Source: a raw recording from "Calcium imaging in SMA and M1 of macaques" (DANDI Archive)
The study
The authors image projection neurons in deep layers of the supplementary motor area (SMA) and primary motor cortex (M1) of four rhesus macaques, at rest or during arm reaching, to compare activity between conditions and test for synchrony and repeating sequences.

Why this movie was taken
It is one recording of that collection, a rest session (no task, no stimulus) in SMA of awake female macaque Q, 5 years old. AAV-delivered GCaMP6f, mainly in projection neurons, brightens as calcium rises with firing. A head-mounted one-photon miniscope views the tissue through an implanted gradient-index lens. Left: raw fluorescence, mostly out-of-focus glow. Right: same field as band-passed dF/F above each pixel's 25th percentile in the clip, asinh scale from 0 (black) to +4.2% (white); active neurons appear as bright spots, fine speckle is noise, and tissue movement can outline vessels or steady spots. The clip runs 0 to 59.64 s in 200 frames, about 0.3 s apart, each averaging 3 raw frames (about 10 Hz), so fast changes are blurred. It is an excerpt placed around one randomly chosen event from the authors' table. Motion and bleaching are uncorrected; spatial scale is not recorded; orientation may be altered.

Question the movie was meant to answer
Which neurons in this SMA field, if any, change their calcium signal at rest, when, and how are such changes related in time between cells?

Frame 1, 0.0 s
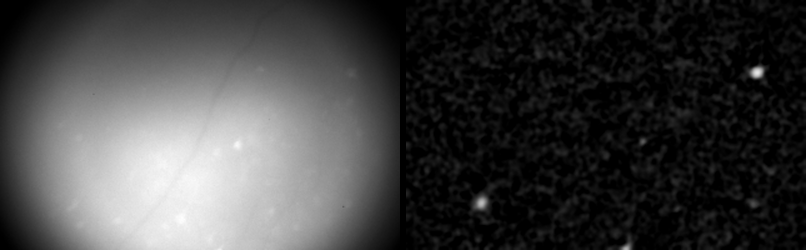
The system is a patch of supplementary motor area in an awake, resting macaque. Its labelled cells are mainly deep-layer projection neurons, which carry cortical output to other motor areas, subcortical targets and, for some, the spinal cord. When such a neuron fires, voltage-gated channels admit calcium. GCaMP6f binds it and brightens within tens to hundreds of milliseconds, then dims over roughly a second or less as calcium is cleared, so a bright soma reports recent spiking, most readily bursts. A blood vessel crosses the tissue as a thin dark line because haemoglobin absorbs light. With no task or stimulus, any change here should reflect ongoing activity, and the question is whether cells fire independently or together.

At the start, activity is sparse. Three compact, soma-sized spots stand well above their own baselines: two on one side of the vessel, one of them cut by the field edge, and one on the other side. Each matches a spot in the raw fluorescence, which supports real cells. The brightest raw soma, near the vessel, is barely raised, so its brightness is mostly steady, perhaps from high expression or resting calcium. Most other labelled cells sit near baseline. The three are elevated together, but one frame cannot show whether they began together.

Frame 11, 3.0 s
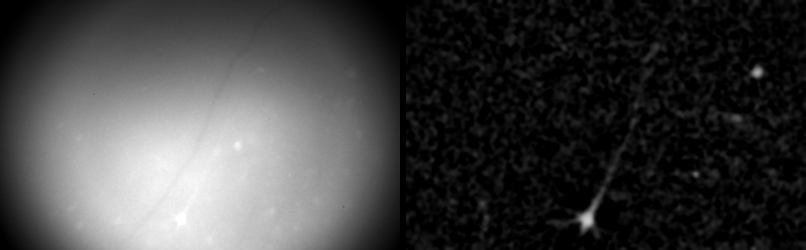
A pyramidal projection neuron fires strongly between 2.4 and 3.0 s, probably in a burst. Its soma, short basal dendrites and long, straight apical dendrite all rise from near baseline, and the raw view brightens along the soma and proximal dendrite too. Back-propagating spikes opening dendritic calcium channels would explain this, though dendritic calcium spikes could contribute. The signal weakens with distance from the soma, but the frames are too slow to show which way it spread. Because much of the dendrite lies in view, the imaging plane probably runs along the cell's apical axis.

Meanwhile, the three initially active cells decline at different rates. The edge cell fades first, reaching baseline by about 2.4 s. The cell across the vessel falls steeply and is weak by 3.0 s, whereas the other cell on the burster's side dims slowly and stays clearly raised. Decay over seconds outlasts a brief GCaMP6f transient, suggesting tapering firing or slow calcium clearance. The burst begins as these signals fall, so it shows no shared onset with them.

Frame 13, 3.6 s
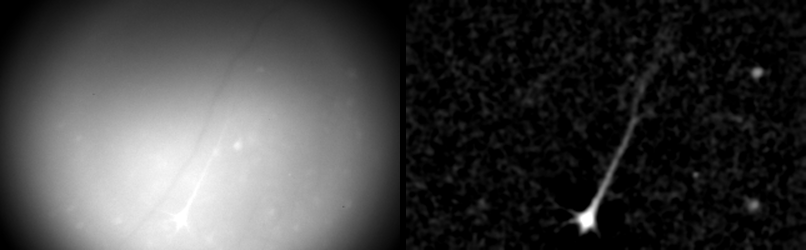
The pyramidal neuron is still accumulating calcium, so it probably kept firing rather than emitting one brief burst. GCaMP6f would normally peak well within the time since the signal began. The steepest gain comes by 3.3 s, when the soma reaches the top of the display scale, hiding any further somatic rise. The apical dendrite still strengthens slightly to 3.6 s, revealing a probable side branch, and the basal dendrites sharpen. This cell-wide rise fits repeated back-propagating spikes, though dendritic calcium entry may add to it. The dark surround comes from band-passing, not inhibition of neighbours.

A second neuron probably starts firing at 3.6 s, on the same side of the vessel and well away from the bursting cell. Its compact signal jumps within one frame, and a faint raw soma beside a fixed dark speck brightens with it while the tissue stays still. Its onset trails the burst by about 0.9 s, so the two did not start together. The initially active cell that remains, also on this side of the vessel, stays raised and dims slowly.

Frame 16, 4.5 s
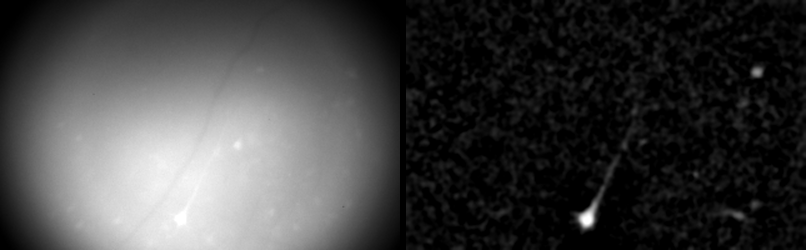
The pyramidal neuron's calcium begins to fall after 3.6 s, so its firing has probably slowed or stopped. The distal apical dendrite and basal dendrites lose signal first. The proximal apical dendrite then fades more gradually, while the soma's core stays at the top of the scale, hiding any early decline there. Thin dendrites can clear calcium faster because they have more pump-bearing membrane per volume, and slower somatic than dendritic calcium signals are reported in mouse layer 5 neurons (PMC6974354). However, they also started weaker, so an equal proportional decay would sink them into noise first; an inward retreat of calcium is not shown.

The neuron beside the dark speck dims step by step, losing about half its displayed signal by 4.5 s. A one-frame rise and smooth decay over about a second are what a few spikes would give with GCaMP6f. Near it, a short, elongated signal jumps up at 4.2 s and is weaker at 4.5 s. The raw view brightens there too without a matching tissue shift, so this is probably a stretch of another neuron's dendrite. The initially active cell that remains stays raised, so it does not share the burster's time course.

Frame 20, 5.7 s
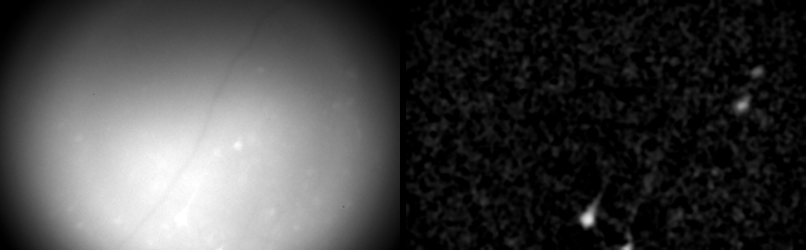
One new neuron and one returning neuron probably fire as the pyramidal burster clears calcium, so activity is staggered rather than shared. The new cell jumps above a barely raised level at 5.1 s, holds through 5.4 s and is still bright at 5.7 s. It matches a faint raw soma, and its persistence suggests continued spiking rather than a single spike. The nearby initially active cell keeps dimming, so these neighbours are not co-varying. The returning cell is the edge neuron that was active at the start and had reached baseline. It is faintly raised at 5.4 s and bright at 5.7 s, with a faint process and raw brightening, so it fires in separate bouts.

In the burster, the apical signal shortens to a proximal stub by 5.7 s. The soma shrinks and dims, and its raw contrast falls, supporting the end of strong firing. The elongated signal has weakened by 5.1 s and lingers faintly, as expected of a decaying dendritic transient. These onsets alone do not establish a repeating sequence.

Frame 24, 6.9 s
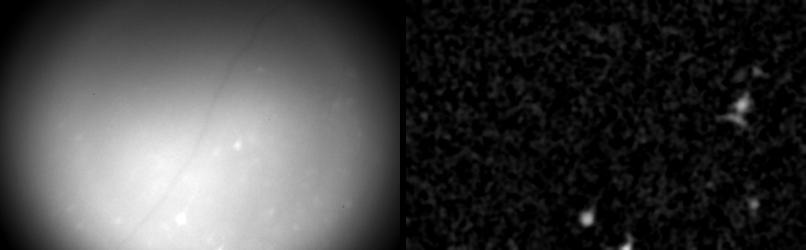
The returning edge neuron is now better supported as a real firing cell. By 6.0 s a long, thin process rises with its bright soma, as expected if spikes spread calcium into a dendrite. The process then fades while the soma stays bright to 6.9 s, so firing has probably slackened or continues at a lower rate. The diffuse fluorescence of the whole field also rises briefly around 6 s. Out-of-focus neuropil activity could produce that glow, but so could a change in blood volume or illumination.

The pyramidal burster keeps clearing calcium, losing its apical stub and dimming at the soma. On the same side of the vessel, the neuron that rose at 5.1 s stays elevated and brightens again at 6.9 s, suggesting renewed spiking, while its initially active neighbour sinks toward noise. A curved signal beside it appears at 6.0 s, weakens, then returns at 6.9 s, and is probably a dendrite. The neuron beside the dark speck also jumps at 6.9 s. The tissue is still at this moment and the raw view brightens at both places, so these are probably near-simultaneous spikes. One coincidence does not establish shared input.

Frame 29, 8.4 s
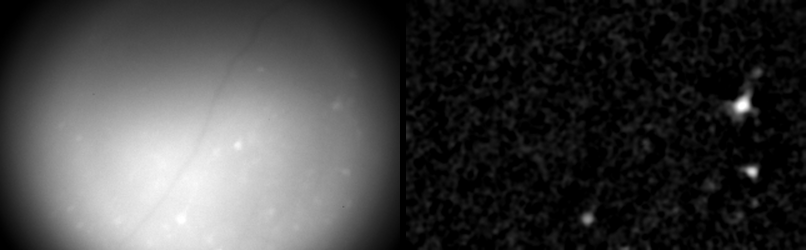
Firing passes to another neuron, then returns to one already active. The new cell is barely raised at 7.2 s, but by 7.5 s its soma is bright in both views and a process lights up, reaching farther by 7.8 s. This probably reflects a short burst whose spikes spread into a dendrite. The process then fades, and the soma dims slightly by 8.4 s, as expected if firing slackens. No other cell jumps at its onset, making tissue movement an unlikely cause.

The neuron that rose at 5.1 s holds a moderate level, strengthens slightly at 8.1 s, and brightens sharply at 8.4 s with short processes and a clearer raw soma. New spiking is probably adding calcium before the earlier load has cleared. Its surge trails the new cell's by about 0.9 s, while the burster dims and the edge neuron nears baseline, so firing remains staggered.

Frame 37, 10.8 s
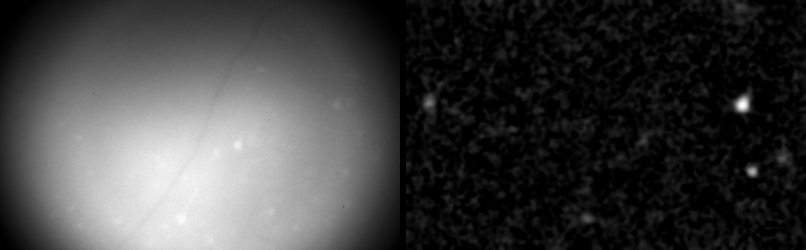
The neuron that surged at 8.4 s probably keeps spiking until about 8.7 s, when calcium in several tapering dendrites around its soma is strongest. It then begins to clear the load. The thinner dendrites fade by 9.3 s, while the thicker stub shortens more slowly and the soma shrinks. Its core is still at the top of the scale at 10.8 s, so the somatic decay cannot be timed.

The neuron that began firing at 7.5 s loses its short process and dims until 9.9 s, then brightens modestly by 10.5 s. A few new spikes would explain this, with no matching rise in the surging neighbour. The original burster keeps fading towards baseline, about 8 s after onset, which suggests slow clearance or weak residual firing.

Between about 10.2 and 10.8 s, three further signals emerge: a soma-sized one across the vessel near the field edge, a fainter one beside the active pair, and a diffuse patch at the field margin beyond that pair. Their onsets fall within about two frames of each other while the tissue stays still. Near-coincident firing, perhaps with shared input, is therefore plausible, although the two faint signals could be out-of-focus cells or neuropil.

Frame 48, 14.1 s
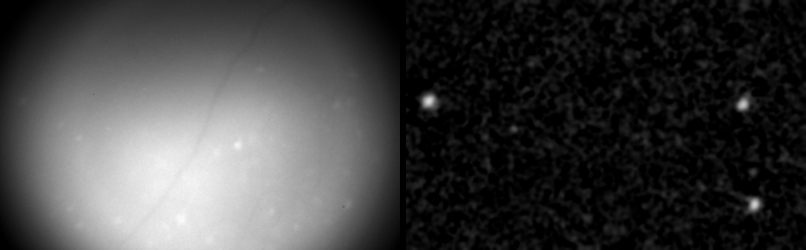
A group of structures becomes active almost together, then one more neuron fires alone. The edge-lying cell across the vessel is now well supported. Its soma and a long process rise by 11.4 s, and the soma brightens further to about 12.6 s, as expected if repeated spikes load calcium into a dendrite. The process is largely gone by 13.5 s, and the soma then dims, so firing has probably slackened. A small spot near the process's end builds to about 12.9 s and outlasts it, so it could be a second cell. The signal beside the active pair and the marginal patch peak near 11.1 s and fade slowly. A thin, straight process also lights up beside the burster from 11.1 to about 12.3 s, probably a dendrite whose soma lies beyond the edge. These onsets within about a second permit shared input, though their peaks and decays differ.

The neuron beside the dark speck jumps at 13.2 s and is brightest at 14.1 s, over two seconds after the edge-lying cell, with a probable faint process. Meanwhile, the surging neuron holds high until about 12.9 s, then declines, and the neuron that began at 7.5 s nears baseline.

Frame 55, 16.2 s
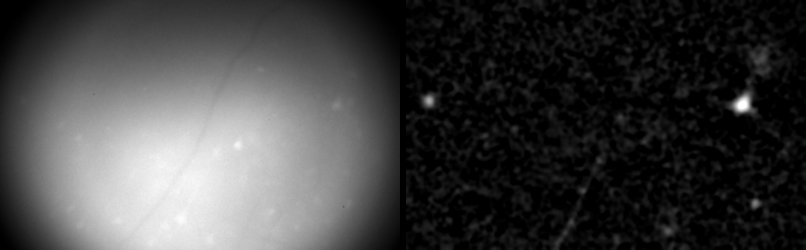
The surging neuron begins a new bout of firing before it has cleared its last load. Its soma declines until 15.0 s, is much brighter by 15.6 s, and is at the top of the scale by 16.2 s, with short tapering processes and a clearer raw soma. A rise lasting this long suggests repeated spikes, again loading the proximal dendrites. A broad, diffuse patch nearby emerges by 15.0 s, before this rise, and strengthens to 15.9 s. It could be an out-of-focus neuron or neuropil, so related activity is possible but not established.

The neuron beside the speck dims steadily after 14.4 s and is still visible at 16.2 s, consistent with a short bout and clearance over about two seconds. The edge cell across the vessel clears more slowly. At 16.2 s a long, straight process appears, diverging from the vessel. It follows the path of the process seen beside the burster near 12 s, so it is probably the same dendrite active again, with its soma beyond the field edge.

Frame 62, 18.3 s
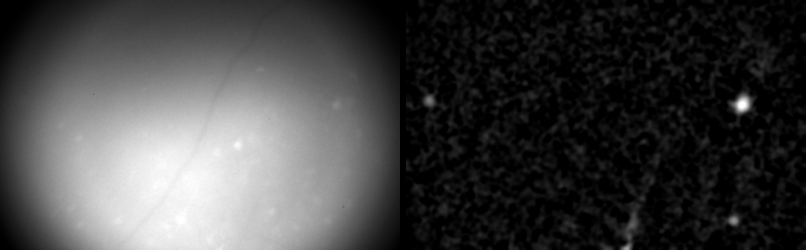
A cell near the field edge and the recurring edge neuron probably become active together as the surging neuron stops adding calcium. At 18.0 s a soma-sized spot jumps over a faint raw spot near the bursting side's field edge, and in the same frame the edge neuron that fired near 6 s starts to rise. By 18.3 s it is stronger and continues into a long, tapering process, as expected if spikes load a proximal dendrite whose soma lies at the edge. The whole field's diffuse glow brightens too, which could be neuropil activity or a blood-volume or illumination change. Shared input is therefore possible, but one pairing could be coincidence; the tissue barely shifts, so movement is unlikely.

The long process seen at 16.2 s breaks into beads at 16.5 s and is lost by 16.8 s, fitting a brief dendritic transient. A soma-sized signal near its upper end, across the vessel, appears at 16.5 s, peaks at 16.8 s and largely fades by 17.4 s, perhaps a brief burst in a separate cell. A second spot on the burster's side rises with it. The surging neuron loses its tapering processes and shrinks slightly by 18.3 s, suggesting slackened firing, while the opposite edge cell keeps clearing.

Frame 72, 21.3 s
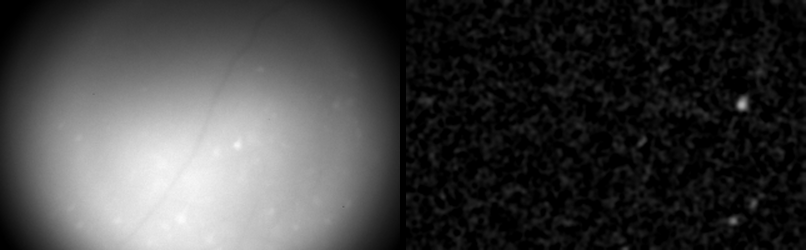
Most active neurons are now clearing calcium, so the patch enters a quieter spell. The surging neuron declines gradually, and from about 19.2 s its soma dims steadily to 21.3 s without renewed gain, supporting the end of its second bout. At the field edge, the recurring neuron and the soma that started with it at 18.0 s rise together and peak within about a frame of each other, near 18.6 to 18.9 s. The dendrite weakens by 18.9 s and shrinks to a stub by 19.2 s, while the edge soma fades faster than its partner. Their bouts therefore matched in onset and peak but not in decay, which could reflect different firing tails or different calcium clearance. The opposite edge cell fades unevenly to near baseline.

At 21.3 s the neuron beside the dark speck begins to brighten again in both views. A thin sliver beside the steadily bright soma near the vessel shows that the tissue is slightly displaced, but the displacement is slow, so a sudden rise at one soma is more likely a small new bout.

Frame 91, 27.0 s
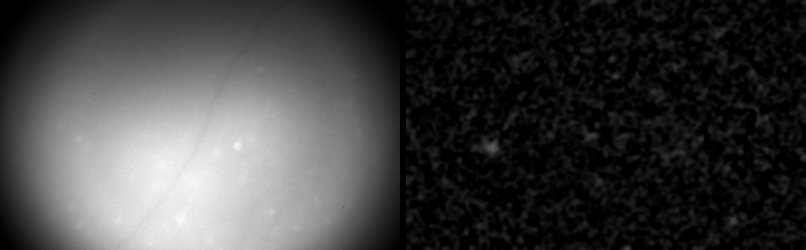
Sparse firing continues through this quiet spell, now in smaller bouts. The surging neuron adds no visible calcium and clears its last load smoothly from 21.3 to 24.0 s, reaching near baseline by about 25.2 s. That slow decline suggests slow clearance of a large load, perhaps with tapering spikes.

Three cells fire small bouts between 21.3 and 22.2 s: the neuron beside the speck, the initially active cell across the vessel, which brightens from 21.6 s, and the recurring edge neuron, which is bright by 22.2 s with a short process. Their onsets are spaced by about a frame, so shared input is possible but not established. The edge neuron fades by 24.0 s and fires weakly again at 25.2 s, when the soma that started with it at 18.0 s is also modestly raised.

Other neurons across the vessel then fire in turn. One beside the vessel jumps at 25.8 s and decays over about a second. Another, more diffuse, rises at 26.7 s and is strongest at 27.0 s, with raw brightening but no sharp outline, as expected of a cell slightly out of focus.

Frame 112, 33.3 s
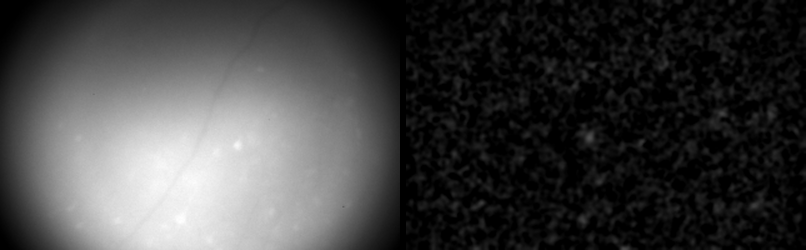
The patch stays mostly quiet, with a few neurons firing in small bouts. The diffuse signal across the vessel fades over about two seconds, as expected after a few spikes. The recurring edge neuron is faintly raised at 28.2 s, near baseline at 29.1 s, rises at 29.7 s and peaks near 30.3 s. It has mostly cleared by 32.4 s, as expected from a short run of spikes. A faint, broken streak lines up with it at 30.0 s and could be its dendrite, although the streak is little stronger than the noise.

A compact spot over a faint raw soma on the same side builds from about 30.3 s, peaks at 31.2 s and has largely faded by 32.4 s, probably another brief bout. A further spot cut by the field edge across the vessel rises at 30.6 s and peaks near 31.5 s. Both begin after the edge neuron, so the three follow one another rather than sharing one onset. At 32.7 s the neuron beside the speck and the cell beside the vessel that fired at 25.8 s rise in the same frame. The first decays at once, while the second strengthens to 33.3 s.

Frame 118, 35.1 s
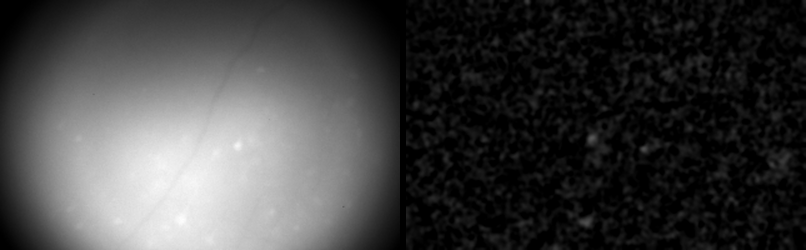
A neuron across the vessel, close to it, is probably firing in small spike groups. Its diffuse signal of 33.3 s weakens by 33.9 s, then a compact, soma-sized spot strengthens at the same place from 34.2 s, peaks at 34.5 s and persists, weaker, to 35.1 s. Its raw soma brightens modestly too. The same spot was active near 26 s, so this is a repeatedly active cell rather than a chance flicker.

The original pyramidal burster's soma appears faintly raised from about 32.4 s and stronger at 34.8 and 35.1 s, but its raw contrast does not change. In those frames the tissue drifts slowly by a fraction of a cell width, and a small sliver appears at the margin of the steadily bright soma near the vessel. Drift therefore explains both signals better than co-activation does. A diffuse patch emerging in the dim periphery at 35.1 s lies over the cell that was active near 11 s, so it may be firing again, although it is still weak. Overall, the patch remains quiet, with no large burst.

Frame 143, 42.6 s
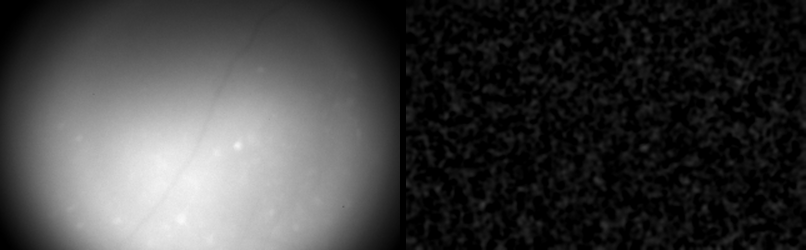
Three neurons fire further small bouts in turn, then the patch falls almost silent. The cell in the dim periphery, active near 11 s, rises clearly by 35.4 s and decays slowly over the next few seconds. The compact soma across the vessel jumps to its brightest at 36.3 s, is weaker at 37.5 s and is lost by 39.0 s, so it fired again and then stopped. The surging neuron, silent since about 25 s, fires once more: it rises from 36.6 s, peaks at 36.9 s and has largely faded by 39.0 s, a much smaller bout than before. The neuron beside the speck follows at 37.2 s, so these onsets are spaced by about 0.3 to 0.9 s rather than shared.

The tissue sits slightly displaced until about 42 s. The sliver beside the steadily bright soma lasts through this displacement and fades with it, as do faint dots at other bright somata. These are drift, not firing. By 42.6 s nearly every cell is at baseline, with no burst spreading through the patch.

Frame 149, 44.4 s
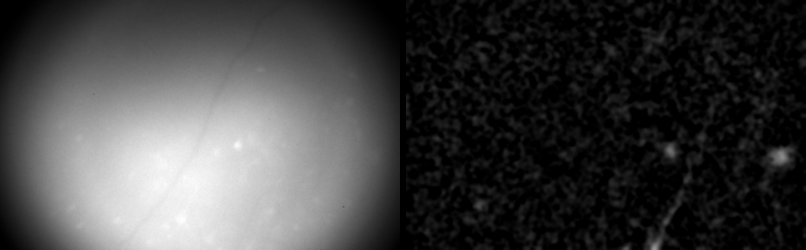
Activity returns from near silence as several labelled structures become active within about 1.5 s. The initially active soma across the vessel and a new edge signal rise in the same frame, at 42.9 s. The soma is at its brightest at once and then fades, as expected after a few spikes. The edge signal by 43.5 s extends along a long, straight process, probably the dendrite of a neuron whose soma lies at or beyond the edge, farther from the vessel than the recurring edge neuron. This process dims at 43.8 s, brightens and lengthens at 44.1 s, then weakens distally, so two closely spaced spike groups probably loaded it.

On the same side, the peripheral soma that fired at 35.4 s builds from a faint start at 43.2 s to its strongest level at 44.4 s, suggesting continued firing. The recurring edge neuron rises modestly at 43.8 s, and another soma joins at 44.1 s. The tissue shifts too slowly to create these jumps. The clustering could reflect shared input, but staggered onsets argue against a single synchronous burst, and clusters of this size can arise by chance among independently active cells.

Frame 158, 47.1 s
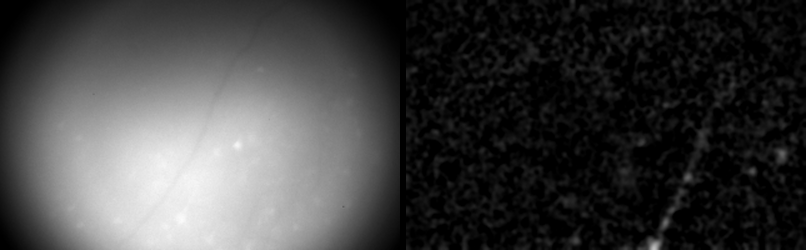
The edge neuron probably fires in repeated spike groups, reloading its long dendrite while neighbouring cells clear calcium. The process shortens and weakens to 45.3 s, then recovers from 45.6 s. Both its base and shaft are stronger at 46.8 s, and by 47.1 s the signal reaches farther than before as a beaded line. Back-propagating spikes would explain this, perhaps with local dendritic calcium entry. The beads could be real varicosities or uneven focus along a thin dendrite. Because other cells dim meanwhile, a field-wide focus change is unlikely.

The peripheral soma that built up to 44.4 s declines slowly and unevenly, so its firing has probably slackened, while the soma that joined at 44.1 s is weak by 45.0 s and lost by 45.9 s. Beside the peripheral soma, the neuron that burst at 7.5 s fires again: it jumps at 44.7 s, then decays but stays raised to 47.1 s. A separate compact signal appears one frame later, at 45.0 s, and fades by about 45.6 s. Shared input is possible, but these onsets are staggered and the edge neuron's main recovery follows them, so one synchronous event is not supported.

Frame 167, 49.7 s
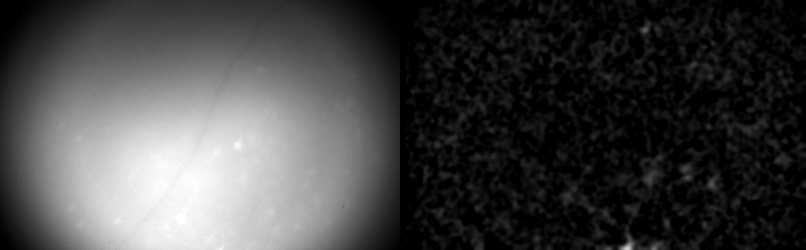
The edge neuron's firing probably slackens after 47.4 s, and its dendrite clears calcium while the peripheral soma's long decline continues. The process loses its far end by 48.0 s, breaks up by 48.6 s and leaves little beyond its base by 48.9 s. One bead stays in place to 49.2 s, outlasting the thinner shaft; it could be a thicker stretch of dendrite that clears slowly or a separate small soma overlapping it. The neuron that fired again at 44.7 s is nearly lost by 49.2 s.

The recurring edge neuron, lying slightly toward the vessel, starts firing again at 49.5 s and is bright by 49.7 s in both views. Three soft patches rise with it, one near the lingering bead, and the diffuse glow of the whole field is also climbing. Shared input, dendrites or out-of-focus neuropil are possible, though blood-volume or illumination changes could contribute to the glow. The steadily bright soma is not outlined, which weighs against movement. Across the vessel, a small spot is stronger from 48.6 s. It has no distinct raw soma and was also raised while the tissue lay displaced near 40 s, so firing is uncertain.

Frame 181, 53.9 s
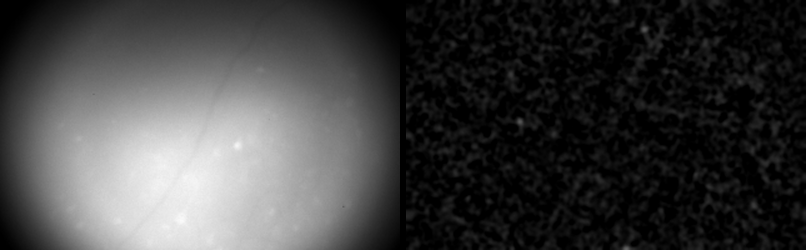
The recurring edge neuron fires a strong bout, and a second neuron beside it probably joins. The edge soma peaks at 50.0 s. From 50.3 s calcium also rises along a long, apical-like dendrite, strongest at 50.9 s. This dendrite enters the field slightly to one side of the bright soma and follows a different path from that cell's own process, so it probably belongs to another neuron whose soma lies beyond the edge. The pair begin within about a second of each other as the whole field's diffuse glow peaks, so shared drive is possible. One soft patch seen at 49.7 s lies on the dendrite's path, near a probable branch point. A diffuse band beside it at 51.2 s could be side branches or neuropil.

The long dendrite fades into noise by about 51.8 s. The edge soma brightens again at 51.8 s, probably with further spikes, then shrinks towards baseline by 53.9 s. Another soft patch sharpens into a compact spot at 51.8 s and then fades, suggesting a separate bout. Across the vessel, the persistent small spot strengthens to 51.2 s and declines, which could be weak firing. A different spot there, faint at 53.3 s and clearer at 53.9 s, may be another onset.

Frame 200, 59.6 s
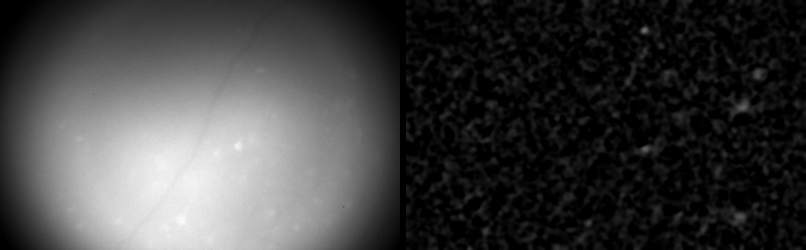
The neuron across the vessel confirms its suspected onset: calcium builds to a peak at 55.4 s and is almost gone by 57.8 s, as expected after a short bout. On the burster's side, the neuron beside the speck jumps at 54.2 s with a short process and rises again at 56.3 s. These abrupt rises, with raw brightening at the first, are firing. The vessel outline and the faint marks at other bright somata instead develop gradually, as slow tissue drift would produce. A small spot and a diffuse patch also rise by 54.8 s, less certainly.

The long dendrite seen near 50.9 s lights up again from 56.0 s, peaks at 56.9 to 57.2 s and is mostly lost by 57.8 s. It appears as two near-parallel lines, and the recurring edge soma stays dim. The dendrite's neuron can therefore fire without that cell.

From 58.4 s the surging neuron brightens again, with a short process at 59.3 s, and its initially active neighbour is weakly raised. The tissue's position is nearly constant over these frames, so renewed firing is probable, whereas weaker dots over raw somata may be drift. The minute therefore shows sparse firing in repeatedly active cells, without clear field-wide synchrony or an established repeating sequence.

